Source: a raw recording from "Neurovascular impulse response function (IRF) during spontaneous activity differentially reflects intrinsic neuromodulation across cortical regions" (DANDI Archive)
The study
The authors use widefield imaging of dorsal cortex in awake, head-fixed mice to ask whether the coupling between spontaneous neuronal activity and haemodynamics depends on neuromodulation. Pupil size, whisking and body movement track arousal.

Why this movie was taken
It is one resting-state recording of many, with no stimulus, not chosen for what it shows; it may be uneventful. Female Thy1-jRGECO1a mouse with EEG electrodes and windows over both hemispheres, anterior up (the picture may be rotated or mirrored). Left: population neuronal calcium (jRGECO1a). Middle: norepinephrine (GRAB-NE). Right: total haemoglobin, i.e. blood volume from reflectance; dilating vessels brighten. All show the same field as change from each pixel's clip median: brighter is more, darker less; outside exposed cortex is black. Single cells are not resolved. 181 frames cover 0-54 s (0.3 s apart); middle and right have real samples every 0.6 s, with one interpolated between. Fluorescence is haemoglobin-corrected, but vessel artefacts can remain; motion and bleaching are uncorrected. Ranges: calcium -6.8 to +10.1%, GRAB -3.5 to +3.9% dF/F, haemoglobin -2.0 to +2.4 uM. No spatial scale. Recorded pupil (% of eye diameter; recording median 41): 33-39 until 18 s, about 18-20 at 36-50 s, 25 at the end.

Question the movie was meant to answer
How do calcium, norepinephrine and blood volume vary across cortex and relate to each other and to arousal at rest?

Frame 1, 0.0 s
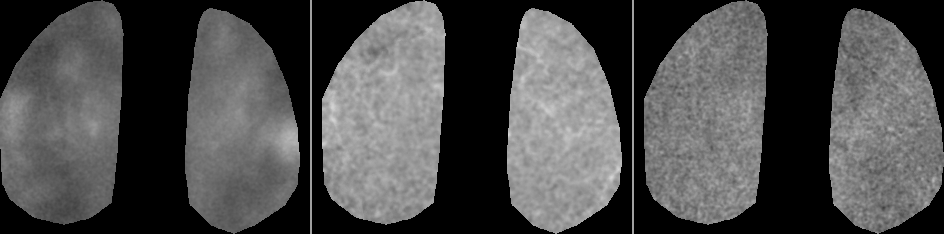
The dorsal cortex of this awake mouse is in quiet rest, with patchy neuronal activity in both hemispheres. Excitatory, mainly pyramidal, neurons carry jRGECO1a, so the calcium signal pools spiking and neuropil activity across many cells. Locus coeruleus axons release norepinephrine widely through cortex, and GRAB-NE reports its extracellular level. Active neurons, with interneurons and astrocytes, normally cause arterioles to dilate within a second or two, raising total haemoglobin, whereas norepinephrine can constrict vessels as well as change neuronal excitability. The recording asks whether this coupling shifts as arousal drifts without a stimulus.

Calcium is highest in lateral cortex on both sides, probably somatosensory territory, with weaker medial patches; this rough mirror symmetry fits callosal and shared thalamic drive. Norepinephrine sits slightly above its clip median and is fairly even, as expected from diffuse release. The thin curved lines in the close-up follow vessels and are probably residual haemoglobin artefact rather than local release. Blood volume is near its median and grainy, with no clear counterpart to the calcium patches, although one frame cannot reveal a delayed response. The pupil, at 33-39% early on, is just below the recording median, suggesting moderate arousal.

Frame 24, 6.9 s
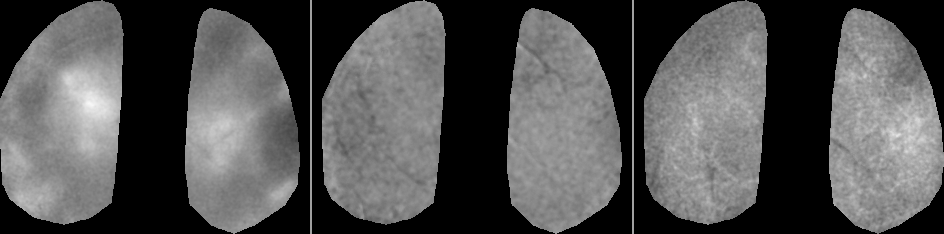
Blood volume is following local neuronal activity at a delay of roughly 1 s, as expected from neurovascular coupling. Calcium rises laterally in the right hemisphere at 1.2-1.5 s, and blood volume is rising there by 1.8-2.4 s. Broad medial calcium activation in both hemispheres at 2.4 s precedes medial blood volume that is already high at 3.0 s and persists to 3.6 s. Lateral calcium on both sides at 5.7-6.0 s, stronger on the right, precedes the right lateral blood volume now, while neurons have already switched back to medial cortex. So the current calcium and blood maps disagree because vessels still reflect the earlier pattern, probably through arteriolar dilation.

Norepinephrine is above its median at 1.2 and 4.5 s, when blood volume is broadly low, then falls as blood volume recovers. Norepinephrine may be constricting vessels, but incomplete haemoglobin correction could produce the same opposition, and the vessel-shaped lines in GRAB-NE favour some contamination. The pupil stays at 33-39%, so no large arousal shift accompanies these swings.

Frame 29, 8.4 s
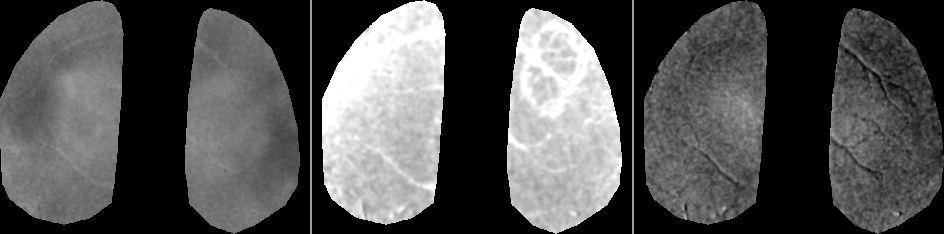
The cortex has probably gone through a brief arousal event: norepinephrine dips at 7.2 s, then rises across both hemispheres by 8.4 s, as expected from a locus coeruleus burst. Just before most of this rise, neurons activate in anterolateral cortex on both sides (7.8 s), possibly motor-related. Activity extends along the lateral left hemisphere by 8.1 s, then calcium becomes low and even, perhaps because release has desynchronised the neurons.

Blood volume peaks around 7.2-7.5 s and keeps a medial patch at 7.8 s, matching the medial calcium of 6.9 s and supporting the delay of about 1 s. It then falls broadly as norepinephrine climbs, with a faint left medial remnant. Constriction is plausible but fast for arterioles, and 0.6 s sampling cannot settle the order. The strongest GRAB-NE signal follows vessels and the anterolateral edge, and vessel lines appear in all three signals, so brain movement or incomplete haemoglobin correction probably exaggerates the release.

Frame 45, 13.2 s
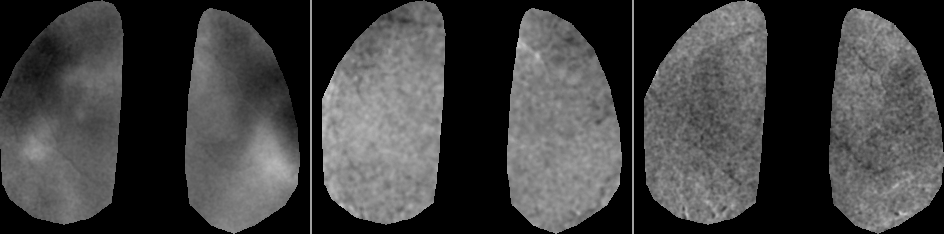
Lateral cortex fires a brief, strong burst: calcium rises laterally in both hemispheres at 9.3 s and surges in the left at 9.9 s, while the weaker right-sided activity lies more posteriorly. By 10.8 s the left patch is below its median, probably because inhibition and adaptation end the shared excitation. Activity then occupies anterolateral cortex on both sides through 12.3 s. By 13.2 s this territory is quiet and posterolateral neurons are active, more strongly on the right, so homologous areas remain linked but unequal.

The left burst has no clear local blood-volume counterpart at 10.8 or 11.7 s, so calcium alone does not predict the vessels. Blood volume instead dips with two GRAB-NE rises: a strong one at 10.2 s (about 2.2%) and a weaker one at 12.0 s, recovering partly after each. Noradrenergic constriction could mask dilation, but the recurring vessel-shaped pattern keeps contamination likely.

The 8.4 s GRAB-NE surge is gone by 9.0 s. It is larger than its small blood fall would predict, and whisking and body movement are slightly raised at 6-8 s, so a brief movement-linked release remains possible. The pupil barely changes, however, and in another mouse a mutant sensor that should not respond to norepinephrine also brightens by about 2% around a movement bout, so release is not shown.

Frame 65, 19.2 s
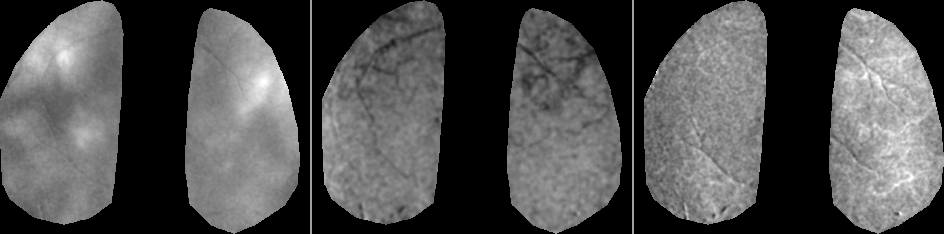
The vessels again follow neuronal activity at a delay of about 1 s, with larger blood swings in the right hemisphere. The posterolateral calcium of 13.2 s precedes posterior blood volume on both sides, stronger on the right, at 13.8-14.4 s. A strong left-sided burst at 13.8 s, with weaker firing on the right, is followed by a broad rise of blood in both hemispheres that peaks at 15.0 s. Right posterolateral activity at 16.2 s precedes a similar patch at 16.8-18.3 s. The strong lateral activation at 15.3-15.9 s, intense on both sides, leaves only about 0.3 uM of extra left lateral blood at 16.2-16.8 s, so vessel reactivity may differ between sides, or window quality may.

By 17.1 s calcium is broadly low, then activity spreads widely and settles in anterolateral cortex on both sides. Blood volume now rises broadly, most in the right hemisphere and its branching vessels, while GRAB-NE falls, especially anteriorly. Less norepinephrine could relieve constriction, and the pupil has eased from 38-39% to about 34%. However, anterior vessel lines in GRAB-NE switch from bright when blood was low to dark now, strengthening the case for haemoglobin contamination.

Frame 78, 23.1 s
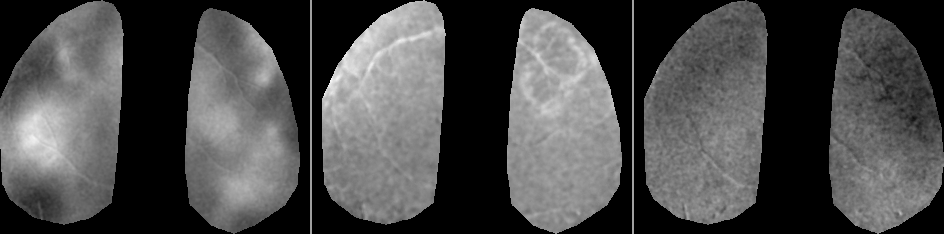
Blood volume follows losses of neuronal activity as well as gains. Central calcium drops symmetrically in both hemispheres at 19.8 s, and blood volume there is low by 21.0 s, including along right medial vessels; less dilator drive probably lets arterioles regain tone. Bilateral anterolateral activity at 19.2 and 20.4 s is matched by relatively high anterior blood volume at 20.4-21.0 s, and the posterolateral burst at 21.0 s, stronger on the right, by posterior blood volume at 21.6-22.5 s. The left hemisphere follows its neurons clearly here too, though with smaller swings.

By 23.1 s blood volume falls broadly, most in right anterolateral cortex, despite renewed calcium activity, especially left lateral. That activity is too recent to have driven dilation. GRAB-NE, lowest around 20.4 s, now rises everywhere, so noradrenergic constriction could contribute. However, its anterior vessel lines again flip from dark to bright as blood falls, so haemoglobin contamination probably inflates the rise.

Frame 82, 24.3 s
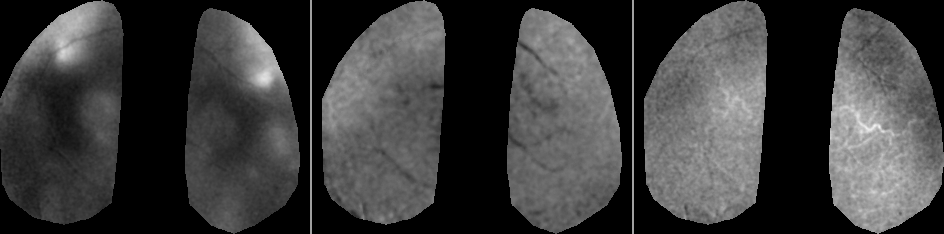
A burst in medial cortex is probably dilating local arterioles. Neuronal activity shifts from left lateral cortex to medial cortex by 23.4 s, strongest on the left and broader on the right, then fades within 0.3 s. Blood volume is still low at 23.4 s, but by 24.0 s it rises in medial and central cortex on both sides. A winding, branching vessel brightens on the right and a fainter one on the left, probably pial arterioles dilating. The right responds more despite its weaker calcium peak, perhaps because its activity was already widespread at 23.1 s. The left lateral burst again leaves no distinct blood patch.

Neurons in anterolateral cortex now fire on both sides while most other cortex is quiet. Blood volume there remains relatively low, consistent with vascular lag.

GRAB-NE peaks at 23.4 s and falls as blood rises. Less norepinephrine could permit dilation, but its vessel lines flip from bright to dark again, so haemoglobin contamination remains likely.

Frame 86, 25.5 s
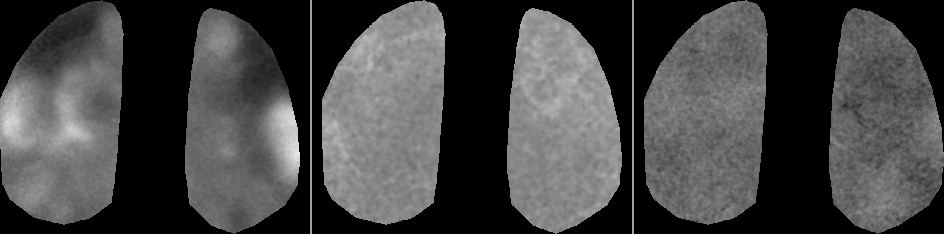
Neurons in lateral cortex, probably somatosensory, fire a strong bilateral burst after the anterolateral activity ends. Calcium rises first on the left at 24.6 s and peaks there at 24.9 s, when the right joins. By 25.2 s activity extends forward along the left lateral edge, but by 25.5 s anterolateral cortex is low on both sides while the right lateral focus persists. Recurrent excitation and callosal drive probably synchronise the burst, and inhibition and adaptation end it.

The medial dilation is brief: blood volume falls from 24.9 s, and the right branching vessel goes from bright to slightly dark by 25.5 s, consistent with arteriolar tone returning after the medial burst faded. The anterolateral burst leaves no clear blood patch about 1 s later; it is too early to judge the lateral one.

GRAB-NE rises from its 24.6 s low as blood falls, so constriction and contamination both remain possible. However, oblique vessel lines are dark in both GRAB-NE and haemoglobin at 24.3 s and bright in both at 25.2 s, so movement explains these better than the haemoglobin contamination I proposed.

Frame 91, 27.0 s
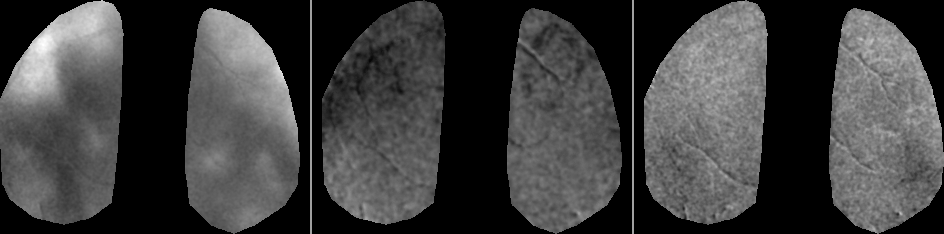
Neuronal activity alternates between central and anterolateral cortex in both hemispheres. The lateral burst gives way to central and medial firing at 25.8 s. By 26.1 s this pattern reverses: anterolateral neurons are active and central and lateral ones quiet. Activity returns more weakly to medial cortex at 26.4 s, fades, then surges anterolaterally at 27.0 s, most strongly on the left. Callosal and shared thalamic input probably keep the sides together, while competing networks or successive excitation and inhibition could produce the alternation.

Blood volume now answers the lateral burst at about 1 s on both sides (25.8-26.4 s): it stands roughly 0.7 uM above the rest of the hemisphere at the right lateral edge and 0.5 uM above it on the left, where the patch is more diffuse. By 27.0 s blood rises broadly, plausibly after the central activity, but stays low posterolaterally, where calcium had dropped by 26.1 s, strongest on the right.

GRAB-NE dips in left lateral cortex from 25.8 s, near the raised blood volume, then falls widely by 27.0 s. Such a local dip suggests haemoglobin contamination, although reduced norepinephrine could aid the later broad dilation; paired bright-dark vessel edges indicate movement too.

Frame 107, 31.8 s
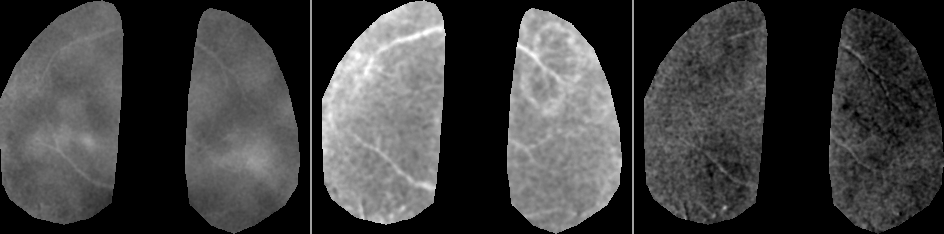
Arterioles respond strongly to the neuronal bursts, then lose the added blood quickly. Anterolateral neurons fire on both sides at 27.9 s (as paired foci) and 28.5 s, and blood volume rises there by 28.8-29.4 s, most on the right. Left lateral neurons burst at 29.4 s, and branching vessels fill through left central and lateral cortex by 30.3-30.9 s. Most of that filling is not local: blood at the burst site is only about 0.35 uM above the rest of the hemisphere, and the right hemisphere dilates as widely without a comparable lateral burst. Shared vascular drive therefore probably adds to local coupling.

By 31.8 s blood volume is low everywhere despite moderate posterior-central calcium, which is too recent to act. Calcium had fallen across the left hemisphere from 30.3 s and on both sides by 31.2 s, so loss of dilator drive probably contributes. GRAB-NE meanwhile jumps, and noradrenergic constriction could hasten the fall, but GRAB-NE was lowest along vessels, anteriorly when anterior blood rose and then more widely as dilation spread. That spatial match favours haemoglobin contamination; bright-dark vessel edges now suggest movement too. The pupil has narrowed to 24-25%, so arousal is falling.

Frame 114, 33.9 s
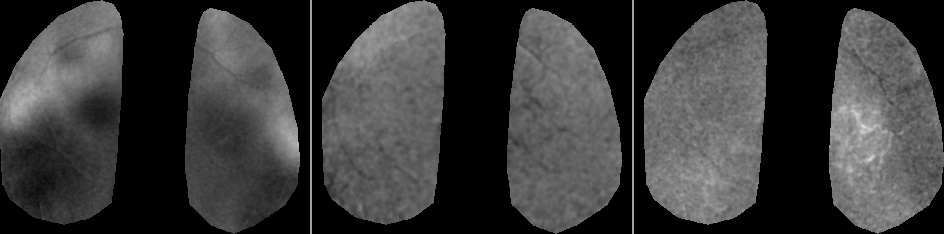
Cortical neurons now swing between strong silence and strong firing, in slow-wave-like fashion that would fit falling arousal. Posterior cortex activates on both sides from 32.1 s while anterolateral cortex falls silent; by 33.0 s medial neurons fire, most strongly on the right. The pattern reverses by 33.3 s: anterolateral neurons surge, and activity persists at the lateral edges at 33.9 s while medial and posterior cortex quietens. Network inhibition followed by rebound excitation could produce this.

Blood volume follows: posterior cortex rises by 33.0-33.3 s, right anterolateral cortex stays low after its silence, and the right medial burst is answered at 33.6-33.9 s. There, branching vessels that were dark at 32.4 s turn bright, probably arterioles dilating. The left medial burst is answered too, by a rise of about 0.7 uM from 33.0 to 33.6 s, but from a lower start, so it only reaches the level of its surroundings and forms no separate patch.

GRAB-NE stays high until 32.4 s, then falls as blood recovers, so relief from noradrenergic constriction may permit dilation. As the right medial branches fill they become slightly darker in GRAB-NE than the tissue around them, and GRAB-NE stays highest in the left anterolateral cortex that fills last, so residual haemoglobin signal probably contributes.

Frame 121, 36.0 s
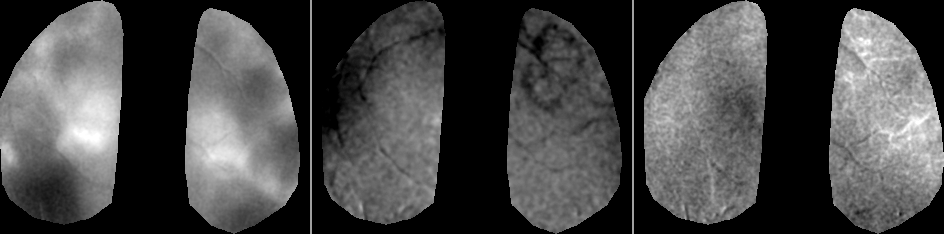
Neuronal activity shifts from lateral to medial cortex, with a widespread burst on the way, as arousal probably falls and the pupil reaches about half its early size. Anterolateral neurons fire through 34.2 s, most strongly on the left, then most cortex goes quiet at 34.5 s. Lateral neurons rebound on both sides by 34.8 s, and by 35.1 s firing is widespread, covering most of the right hemisphere. It narrows to lateral cortex at 35.4 s, strongest on the left, reaches central cortex at 35.7 s and fires strongly in bilateral medial cortex by 36.0 s. Recurrent spread after shared inhibition could explain this.

Blood volume still reflects earlier activity: central and posterior cortex is low at 34.8-35.4 s after its silence, while anterior cortex stays higher. Right lateral, central and anterior vessels then fill by 36.0 s, about 1 s after the right-sided firing of 35.1 s, probably as arterioles dilate; the left, which was less active then, responds less, and its medial patch remains low beneath the new burst.

GRAB-NE falls mainly in anterior cortex. Falling norepinephrine fits the small pupil, but dark branching vessels on the right match the filled ones, which again points to haemoglobin contamination. The deep left anterolateral dip exceeds the local blood rise, so contamination may not explain everything.

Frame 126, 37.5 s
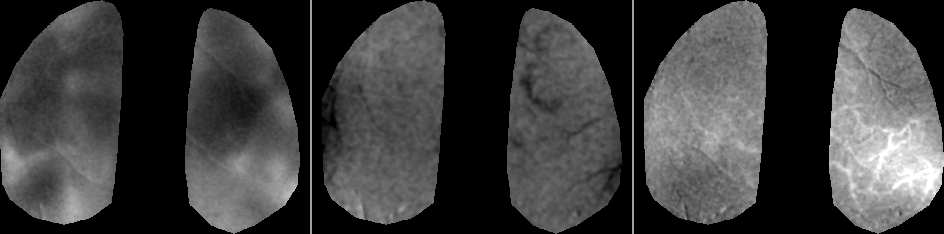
Cortical neurons now alternate between lateral and anterior bursts within about 0.3 s, a delta-like rhythm that fits low arousal, with the pupil now at about 20%. The medial burst gives way to lateral and posterolateral firing at 36.3 s, strongest on the right. Small homologous anterolateral foci then appear, peaking at 36.9 s while most cortex is quiet; lateral cortex rebounds on both sides at 37.2 s and largely falls silent by 37.5 s. Shared inhibition and rebound probably drive this, though 0.3 s sampling may alias a faster rhythm.

Right arterioles probably dilate strongly: branching vessels fill progressively through central and posterolateral cortex. Right posterolateral blood is already 1.7 uM up by 36.6 s, too soon after the 36.3 s burst, so firing there at 35.1-35.7 s probably started the dilation and the later bursts carried it to about 2.0 uM at 37.2 s, while anterior blood volume declines. Left medial cortex also answers its 36.0 s burst, rising by about 1.3 uM by 37.2 s, though from a lower start; left posterior blood stays low, as its neurons do.

GRAB-NE recovers at left anterior cortex but remains low overall, consistent with weak norepinephrine release. New dark posterolateral lines on the right track the filling vessels, again indicating haemoglobin contamination.

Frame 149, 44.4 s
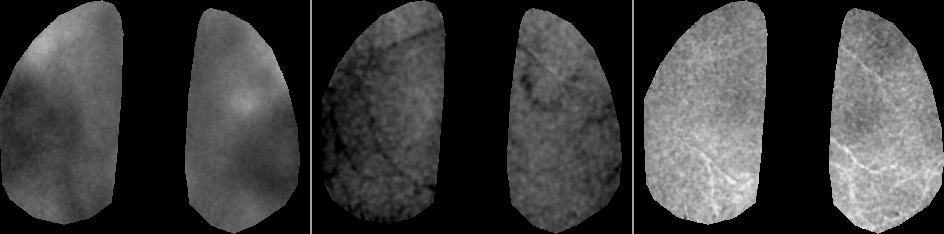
Vessels in central, medial and posterior cortex now follow neuronal firing and silence about 1 s later, while the pupil stays near 18-20%, showing sustained low arousal. The right posterolateral dilation merges into a broad one that peaks in both hemispheres at 39.0 s, about 1.2 s after posterior and lateral neurons fire at 37.8 s, and is mostly gone by 39.9 s. Central neurons are silent on both sides at 38.7 s and again, more deeply, at 39.9-40.2 s, and a winding right medial vessel loses blood by 40.2-40.8 s. Bilateral medial firing at 40.8 s precedes medial filling at 42.0 s. Nearly the whole cortex then falls silent, with calcium more than 3% below its median over about three quarters of it at 42.6 s, a deep down-state-like pause that spares the anterolateral foci; medial blood is low on both sides at 43.2 s.

Strong paired anterolateral foci at 43.2 s leave no matching patch. Posterior neurons on both sides, with left lateral ones, rebound at 43.5 s, and blood rises broadly by 44.4 s, most in posterior cortex, so local coupling at about 1 s accounts for much of this rise.

GRAB-NE climbs to about its median at 43.8 s, then falls by 44.4 s, most on the left. Reduced noradrenergic constriction is possible, but dark left posterior vessel lines match filled ones, favouring haemoglobin contamination, and the pupil shows no comparable swing.

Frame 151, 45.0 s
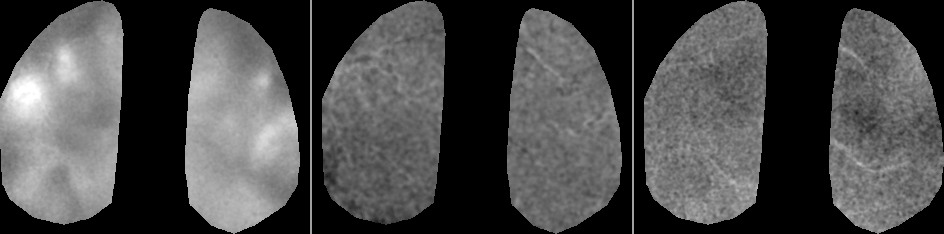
Lateral cortex goes from deep silence to a strong burst within 0.3 s, the silence-and-rebound pattern expected at low arousal, with the pupil still near 18%. At 44.7 s anterolateral neurons surge on both sides while left lateral and posterior cortex falls quieter. By 45.0 s the silent left lateral area fires strongly, with a second focus in front of it, and the right hemisphere answers with weaker lateral and anterolateral foci as most cortex becomes active. Release from inhibition, with callosal or thalamic drive, probably recruits both sides.

Blood volume instead falls broadly, lowest in right central and left anteromedial cortex. The new burst is too recent to dilate arterioles. Right central neurons had been quiet from 43.5 to 44.1 s and posterior ones since their brief 43.5 s burst ended, so loss of dilator drive about 1 s earlier can explain much of the fall; a shared vascular component may add to it.

GRAB-NE recovers in both hemispheres, so constriction is possible. However, its dark left vessel lines fade or turn bright, favouring artefact. The right anterior oblique line stays bright in both GRAB-NE and haemoglobin, so simple opposite-sign contamination cannot explain every vessel; movement may contribute.

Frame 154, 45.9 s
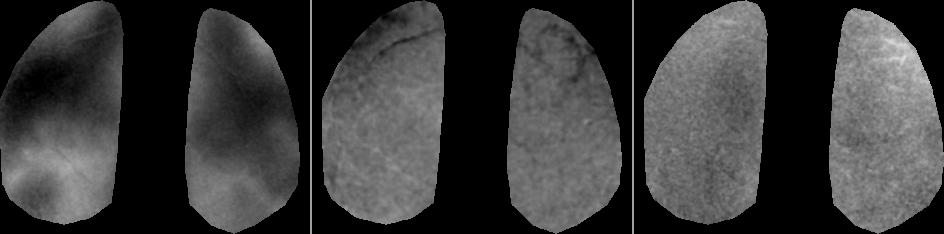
Cortical neurons complete a burst-and-silence cycle in under a second, resembling a slow-wave down-state, as expected with the pupil still at about 18-20%. The lateral burst gives way to widespread firing by 45.3 s, the strongest cortex-wide activation so far (mean calcium almost 6% above its median), greatest in posterior and central cortex, with paired anterolateral foci, while the sites that fired first already quieten. Anterolateral cortex then falls quiet on both sides, and by 45.9 s deep silence covers anterolateral and central cortex, sparing posterior neurons. Adaptation and shared inhibition probably end the firing; right anterolateral edge neurons are already recovering.

Right anterolateral blood volume rises by 45.6 s, about 1 s after the 44.7 s surge, and anterior vessels fill by 45.9 s, so vessels still follow local activity. Left medial blood stays low; the widespread firing is too recent to judge.

GRAB-NE falls anteriorly on both sides, with dark lines near the filled right vessels, suggesting haemoglobin contamination more than locally reduced release. The right oblique line's switch to dark by 45.6 s, without matching filling, still suggests movement.

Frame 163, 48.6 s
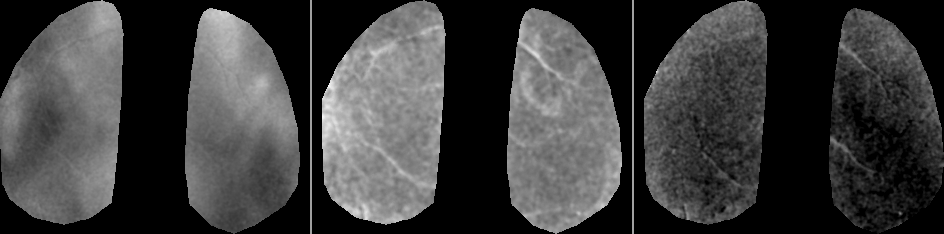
Arterioles fill strongly and then lose that blood within about 1.2 s, the largest vascular swing so far (roughly +1.2 to -1.0 uM), at sustained low arousal (pupil still 18-20%). The widespread firing of 45.3 s, too recent to judge before, is now answered: right branching vessels fill from 46.2 s and left posterior cortex follows by 46.8 s. Posterior neurons meanwhile fall silent at 46.2 s, but medial and central neurons fire again on both sides at 46.5 s, and this second burst is the better match for the broad blood peak at 47.4 s, which includes left and right medial cortex.

Lateral neurons burst on both sides at 47.7 s while central and posterior cortex is quiet, the left fading as a right lateral focus peaks at 48.0 s. This burst is too recent to have dilated arterioles much.

By 48.6 s blood is very low, especially in right central and posterior cortex, perhaps because the quiet there about 1 s earlier removed dilator drive. GRAB-NE, lowest near 47.4 s, climbs sharply, so noradrenergic constriction may contribute; whisking is slightly raised at 46-48 s, but the pupil shows no matching swing. Its right anterior loops flip from dark to bright, suggesting contamination; oblique vessels flip likewise in both GRAB-NE and haemoglobin, favouring movement.

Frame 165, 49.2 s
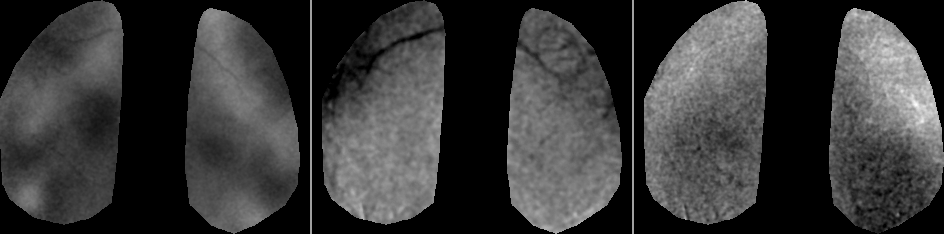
Arterioles are now answering the lateral burst of 47.7-48.0 s, which was too recent to judge before. Blood volume recovers through anterior and lateral cortex on both sides, most in the right anterolateral area about 1.2 s after its focus peaked, where short vessel segments probably dilate. Posterior cortex stays low, especially on the right, where neurons were quiet at 48.6 s, so local coupling shapes this recovery more than shared drive does.

Neurons keep alternating, as expected at low arousal (pupil still 18-20%). Most cortex falls silent by 48.9 s except paired medial foci and anterior cortex. By 49.2 s those medial sites quieten, while mirrored bands from anteromedial to lateral cortex and posterior foci activate, probably through rebound and callosal or thalamic drive.

GRAB-NE falls only anteriorly, with dark vessels, a restricted pattern favouring haemoglobin contamination over diffusely reduced release. Yet its dip is deepest on the left, where blood rises less, so contamination does not explain it fully.

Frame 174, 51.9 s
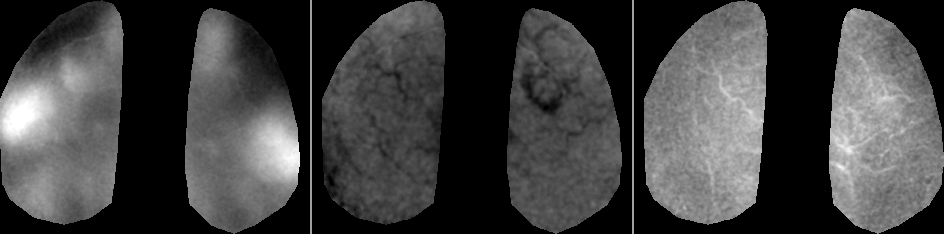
Neurons fire a very strong synchronous burst in medial and central cortex on both sides, and vessels answer about 1 s later. Lateral left and central right neurons are active at 49.8 s; the medial burst peaks at 50.1 s, spreads more weakly at 50.4 s and is gone by 50.7-51.0 s, leaving anterolateral cortex deeply quiet. Lateral neurons rebound at 51.6 s and burst bilaterally at 51.9 s. Shared excitation, then inhibition and rebound, fits low arousal; the pupil is only beginning to widen, to about 22%.

Posterior blood stays low through 50.4 s. Right central cortex is already filling then, too soon for the 50.1 s burst and more likely after the right central activity of 49.5-49.8 s. By 51.0-51.6 s medial cortex fills on both sides, probably through arteriolar dilation: left and right medial blood each rise by about 2 uM from 50.4 s, matching their equal bursts, although the left starts and ends lower and shows fewer branching vessels. Diffuse blood then declines while branching vessels stay prominent; the lateral burst is too recent to contribute.

GRAB-NE falls widely by 51.6 s. Lower norepinephrine could permit dilation, but dark branches over filled vessels favour haemoglobin contamination; the right anteromedial dark ring lacks a clear blood counterpart, so its cause is unclear.

